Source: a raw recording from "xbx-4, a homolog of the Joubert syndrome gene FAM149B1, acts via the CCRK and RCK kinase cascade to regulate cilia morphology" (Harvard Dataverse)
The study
The authors film GFP-tagged XBX-4 in sensory cilia of live worms, wild type or dyf-18 mutant (DYF-18 is the worm's CCRK kinase), in AWA, amphid (head) and phasmid (tail) neurons. The deposit also holds kymographs and particle velocities.

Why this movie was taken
It is one of several recordings of phasmid cilia in the dyf-18 mutant, collected alongside wild-type ones to examine XBX-4 movement. All recordings were deposited, including those filed as not moving or discarded; how this one was classed is not stated, so movement should not be assumed. Grey is XBX-4::GFP, expressed from the xbx-4 promoter (promoter and tag order inferred from the file name). Dendrites and tissue autofluorescence may also appear; no label identifies individual structures. Single plane, one channel (488 nm), 512 x 512 px, 0.133 µm per pixel (field about 68 µm); 215 frames, 0.301 s apart, 0 to 64.4 s. No stimulus is recorded; age, immobilisation and orientation are unknown. Lightly smoothed, fixed contrast with gamma 0.5 (brightest spots may clip), no bleach, drift or focus correction applied here. Material outside the focal plane may be missed.

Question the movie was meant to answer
Where is XBX-4::GFP in the phasmid cilia of a dyf-18 mutant, and does any of it move during the recording?

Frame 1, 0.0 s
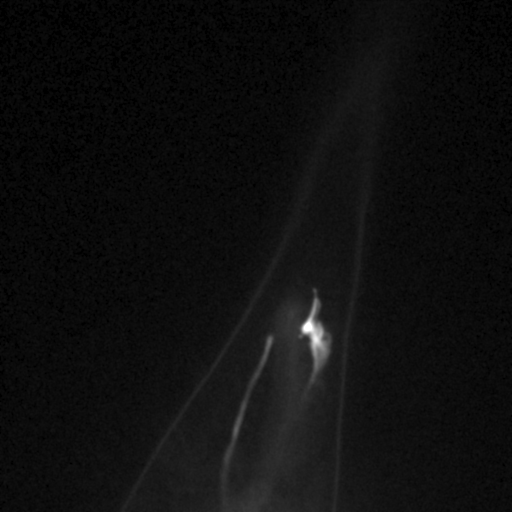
Phasmid neurons PHA and PHB, a pair on each side of the C. elegans tail, send dendrites toward the tail tip. Each dendrite ends in a sensory cilium built on microtubules and enclosed in a channel of sheath and socket glia. In wild-type cilia, kinesin-2 motors carry intraflagellar transport (IFT) trains to the tip and dynein-2 returns them, at roughly 0.5 to 1.5 µm/s. Other work shows that DYF-18/CCRK acts with the MAK-family kinase DYF-5 to restrain cilium length and regulate motors. The test here is where XBX-4::GFP sits without DYF-18, and whether any of it travels.

The cuticle narrows toward the presumed tail tip. XBX-4::GFP is concentrated in one irregular cluster about 12 µm long. Its densest focus, about 2 µm across, is probably a ciliary base or a pile-up of protein. A thin process extends about 5 µm tipward and probably includes a cilium; broad, folded lobes lie on the body side. These lobes could be swollen dendrite endings, misshapen cilia or overlapping neurons. A dimmer process is smooth and at least 20 µm long, too long for a typical phasmid cilium of about 7 to 8 µm, so it is more likely a dendrite. A single frame cannot show whether protein moves.

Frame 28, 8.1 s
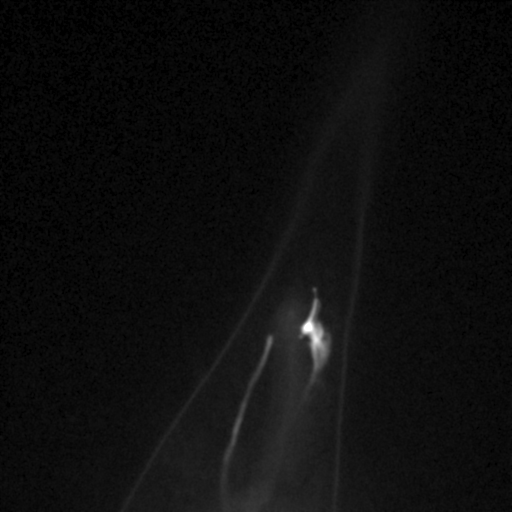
The phasmid ending holds most of its XBX-4::GFP in place over these 8 s, but some of the protein travels. The dense focus, the folded lobes and the smooth dendrite-like process keep their positions, so most XBX-4 is a standing pool, either anchored or exchanging without net change. Exchange within the densest focus could be hidden because its signal may clip.

Along the tipward process, a faint extra patch of XBX-4 leaves the base at about 1 s and reaches the end of the thick shaft at about 5 s, moving at roughly 0.6 µm/s. That is a typical anterograde IFT speed. From about 6 s the knob at the tip brightens, just after the patch arrives, so delivery to a ciliary tip is the likeliest cause. A focus shift is less likely, because the base and the long process hold steady.

The fainter material beside the shaft is probably a second, thinner process. It was brightest near its outer end at the start and has since dimmed, which could mean that a patch there moved on. The patches are only about a tenth brighter than the standing signal, which makes them easy to miss.

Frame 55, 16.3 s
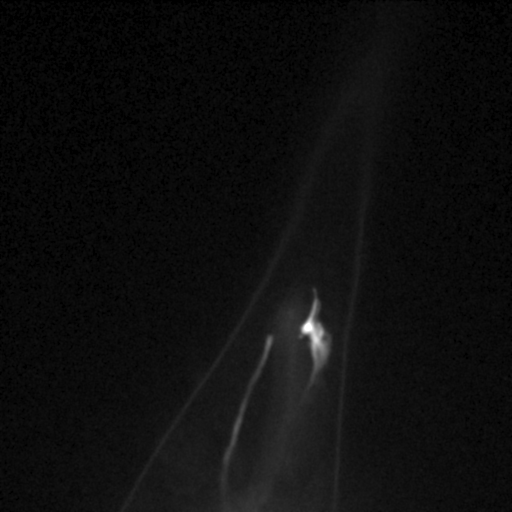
The ciliary tip loses and begins to regain XBX-4::GFP while the rest of the phasmid ending keeps its standing pool. The knob at the end of the tipward process fades from about 10 s, falls to about half its 8 s brightness by 14 to 15 s, and is recovering at 16 s. The shaft beside it and the long dendrite-like process barely change over the same seconds, so a focus shift of the whole ending is a poor explanation. XBX-4 probably left or dispersed from the tip, although no particle is seen returning along the shaft.

Another faint pulse runs up the shaft at about 13.5 to 15.5 s, too briefly for a reliable speed, and a patch brightens the outer part of the thinner process beside it at about 15 to 16 s. The tip starts to recover just afterwards, as expected if traffic refills it.

The outer flank of the lobe beside the dense focus dims at about 8 to 12 s, which sharpens the lobe's edge. This is probably a local shift of protein or a small change of shape. The strand tapering toward the body is probably a dendrite feeding the ending, and shows no lasting change beyond slow fading.

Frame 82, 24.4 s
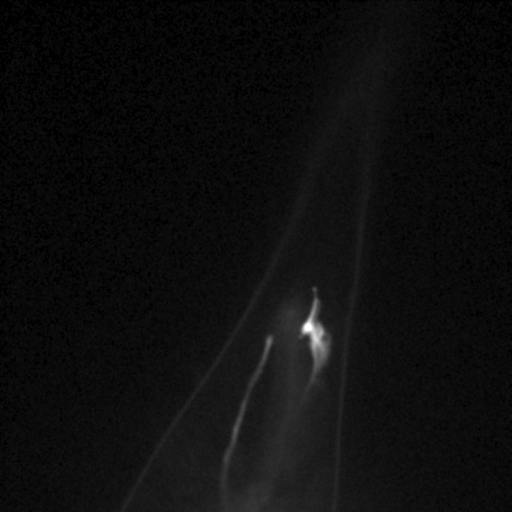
XBX-4::GFP reaches the ciliary tip in further rounds while the standing pool stays put. The knob is bright again by 17 to 18 s, dips by about a quarter at 21 to 22 s, and returns by 24 s. Before this second return, a patch gathers at the end of the thick shaft at about 21 to 22 s, appears in the thin outer segment at about 23 s, and is followed by the bright knob. This order fits delivery by anterograde IFT to a tip where cargo accumulates and then leaves. It fits a fixed tip structure drifting in and out of focus poorly, because the shaft and long process do not flicker with it.

The outward route is visible, but the return is not. XBX-4 could go back in small or fast retrograde trains, or come off and diffuse, and either could be too faint to resolve here.

The long process still ends abruptly, with a slightly beaded end, and shows no travelling particle. It may be a dendrite whose cilium lies out of plane, but this is a guess.

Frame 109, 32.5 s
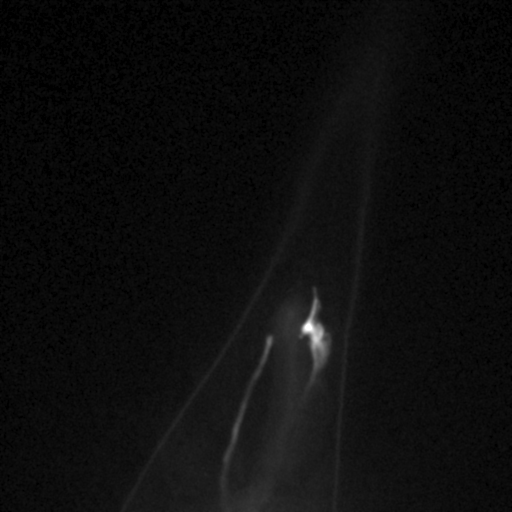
The phasmid ending now shows its clearest traffic: XBX-4::GFP travels tipward along two neighbouring processes. In the main shaft, a patch leaves near the base at about 24 s and reaches the shaft's end at about 30 s, at roughly 0.4 µm/s. In the fainter process beside it, another patch climbs about 2 µm between 25 and 28 s, at roughly 0.6 µm/s. Separate patches at different times make this fainter material a second process, probably the neighbouring cilium of the PHA and PHB pair, rather than haze.

The knob is brightest at about 26 s and then fades by about a third, even as the shaft patch collects at the shaft's end at 30 to 32 s. Cargo may pause at this boundary before entering the thin outer segment. XBX-4 in the shaft rises while XBX-4 at the tip falls, which would not be expected from a simple shift of the whole ending through focus.

The dense focus and long dendrite-like process stay in place. The lobe beside the dense focus stands out more from the lobes behind it, which could be local redistribution or a slight tilt. This plane cannot distinguish a membrane swelling from a folded process.

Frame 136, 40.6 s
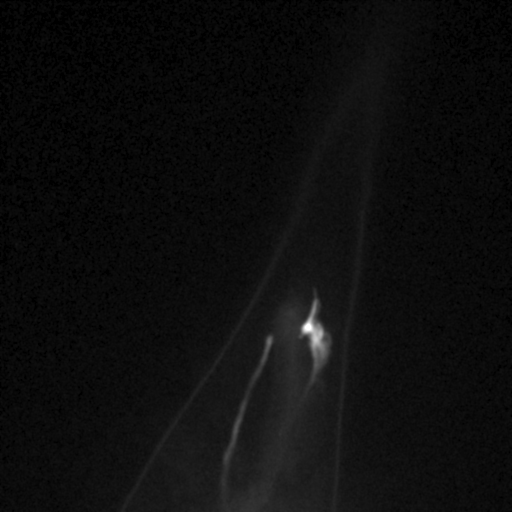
The ciliary tip fills and then empties of XBX-4::GFP within these 8 s, against a standing pool that stays in place. A patch in the thinner side process climbs to the shaft's end at about 34 s, at roughly 0.5 µm/s, and the knob is bright again from about 34 to 37 s. The outer shaft then dims, and by about 39 to 41 s the knob has dropped to about half that level. Gradual bleaching cannot halve one spot in 4 s, and the long process does not fade in step, so loss of protein from the tip is the likelier cause. No single particle is seen carrying it back.

The outermost segment is therefore faint because the tip is in an empty phase. It has not shortened: when the knob is visible at about 35 s, it lies about 0.15 µm farther out than at the start, so the process is slowly extending or straightening.

Another patch begins to leave the base at about 37 to 40 s. The outer lobe has a curved rim, which could be a looped process or a swelling with XBX-4 near its membrane, but the rim has become less distinct since the recording began. This movie alone cannot show that losing DYF-18 caused the shape.

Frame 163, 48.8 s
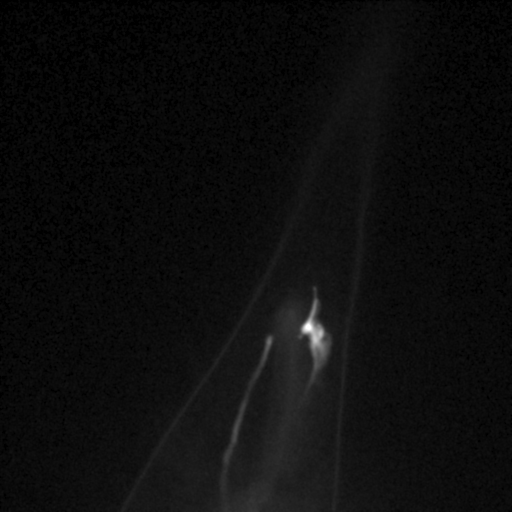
Tipward traffic refills the ciliary tip with XBX-4::GFP after its empty phase. Brief pulses brighten the shaft at about 40.5 to 42 s and 43 to 45 s, too short for reliable speeds, and the knob partly returns by about 43 s. The clearest arrival comes later: a patch sits at the shaft's end at about 46.5 s, moves along the thin outer segment at 47 to 47.5 s, and brightens the knob by 48 s. Bleaching therefore cannot have been the main reason for the fading at 40 s, and protein delivery explains the knob better than a focus shift, because its arrival can be followed.

The dense focus and the long dendrite-like process have not moved. The tip has crept slightly outward, by about 0.2 µm since the start, while the boundary with the thick shaft has stayed still. This could be slow growth or a change in tilt.

The lobe beside the dense focus now looks more like a hook with a brighter outer side. This favours a bent or folded process there over a simple round swelling, though only tentatively. The rim of the outer lobe is too weak to show membrane enrichment.

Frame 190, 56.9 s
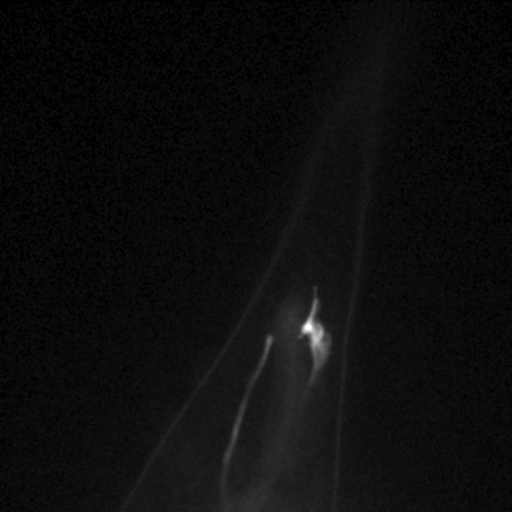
XBX-4::GFP keeps moving toward the ciliary tip after nearly a minute, so the traffic is sustained rather than a single burst. A strong patch climbs the thinner side process between about 50.5 and 54 s, at roughly 0.5 µm/s, and a quicker pulse runs up the main shaft at about 48 to 51 s. The knob is bright until about 50 s and again at 53 to 54 s, then dims from about 55.5 s, leaving the more even end seen at 56.9 s. The dense focus and long process hold their positions through these changes, so they fit arrival and loss of protein better than a tilt of the ending.

While the knob is bright at 52 to 54 s, it lies about 0.25 µm farther out than at the start, so slow extension or straightening continues.

The strand running toward the body is slightly weaker, but nothing is seen travelling out of it. Labelled structures have also faded gradually, the lobes and the long process to a similar extent, as bleaching would produce.

A small spur beside the dense focus stays in place but brightens briefly at about 55 to 56 s. It is probably a short protrusion that can receive XBX-4 rather than an inert deposit.

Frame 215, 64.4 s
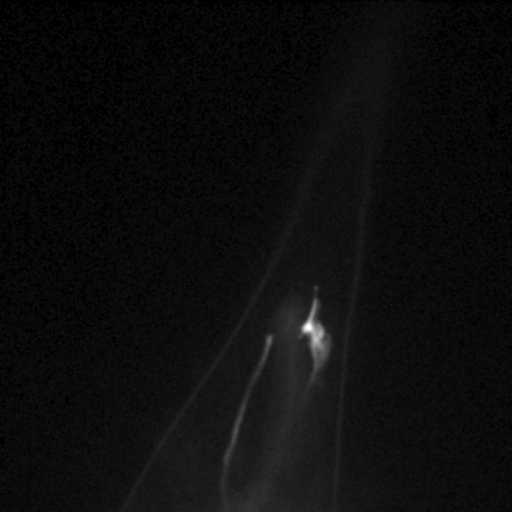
XBX-4::GFP cycles at the ciliary tip once more before the recording ends. The knob is at its dimmest at about 59 to 61 s. Meanwhile a patch builds near the base and moves up the shaft at about 58 to 62 s, the thin outer segment brightens at about 62 to 63.5 s, and the knob is back at 63 to 64 s. Loss of protein before delivery of more fits IFT feeding a turnover site at the tip.

The standing pool persists: the dense focus, folded lobes and long dendrite-like process keep their places. Its signal has fallen by about 29% over 64 s. The long process faded by nearly the same fraction, so bleaching explains most of the loss and no selective emptying is shown.

The knob now lies about 0.3 µm farther from the start of the outer segment than at the beginning. It also leans over less, but the straightening visible in this plane is too small to account for the difference. Slow growth or an out-of-plane tilt remains.

The spur beside the dense focus has lost its separate bead and looks like a short stub, which suggests that its XBX-4 is not fixed. One mutant recording cannot show how losing DYF-18 changes this transport or the folded shape.

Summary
PHA and PHB neurons sense chemicals through cilia at their dendrite endings. In wild type, IFT motors move cargo along ciliary microtubules. Other work shows that losing DYF-18 lengthens cilia, partly through the kinase DYF-5 (PMC9391949). Here most XBX-4::GFP stayed in a standing pool from 0 to 64.4 s: a dense focus (probably a ciliary base or pile-up), folded lobes on the body side, a thin tipward process and a separate dendrite-like process. On top of this pool, faint patches of XBX-4 travelled repeatedly from the base toward the tip, along the main shaft and along a thinner process beside it, the clearest at 0.4 to 0.6 µm/s.

The tip knob brightened and faded repeatedly, being faintest near 14, 40 and 60 s. Several returns followed a patch arriving along the process, while the neighbouring shaft and the long process hardly changed. Delivery and loss of protein therefore explain the knob better than changing focus. The knob also crept about 0.3 µm outward, through slow growth or tilt. The labelled cluster and the long process both faded by about 28 to 29%, as expected from bleaching.

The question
The movie answers this. XBX-4::GFP is in a dense focus, the adjoining lobes, thin processes that are probably ciliary, and a dendrite-like process, although ciliary identity is inferred without a marker. Some of it moves: tipward streaks recur through the recording in the probable cilia, while the long process and the cuticle show none. Return movement toward the base was not resolved, so retrograde transport is neither shown nor excluded. Another dyf-18 recording also has tipward streaks, at about 0.2 to 0.4 µm/s, and a wild-type recording has weaker ones near 0.6 µm/s close to the base. So few worms cannot show whether losing DYF-18 changes the speed.

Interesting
1. XBX-4 drops abruptly along the tipward process, leaving a thin, dim outer segment of about 1.5 to 2 µm. The step stays in place, patches gather there at about 21 and 30 s, and the thinner side process joins there. It could mark the change from doublet to singlet microtubules, both of which occur in phasmid cilia (PMC4263411), or the end of the shorter of two cilia. The step is fairly certain, its meaning is not. Test with tubulin and transition-zone markers, single-neuron labelling and electron microscopy.

2. The body-side lobes are broad and folded, with a hook that stands out more with time and a spur. They could be swollen dendrite endings, bent cilia or overlapping neurons. A second dyf-18 worm also has a side branch at its bright base, whereas the cilia in a wild-type recording look smooth and unbranched, but this is too few to assign a cause. Test with a membrane marker and z-stacks in wild type, mutant and rescued worms.

3. The tip knob fills and empties over roughly 5 to 20 s while slowly moving outward. I favour XBX-4 carried in by IFT and then lost by return or diffusion, with moderate confidence; local tilting of the tip could add to it. Test by photobleaching the knob alongside second-colour IFT and axoneme markers, with focus tracking.

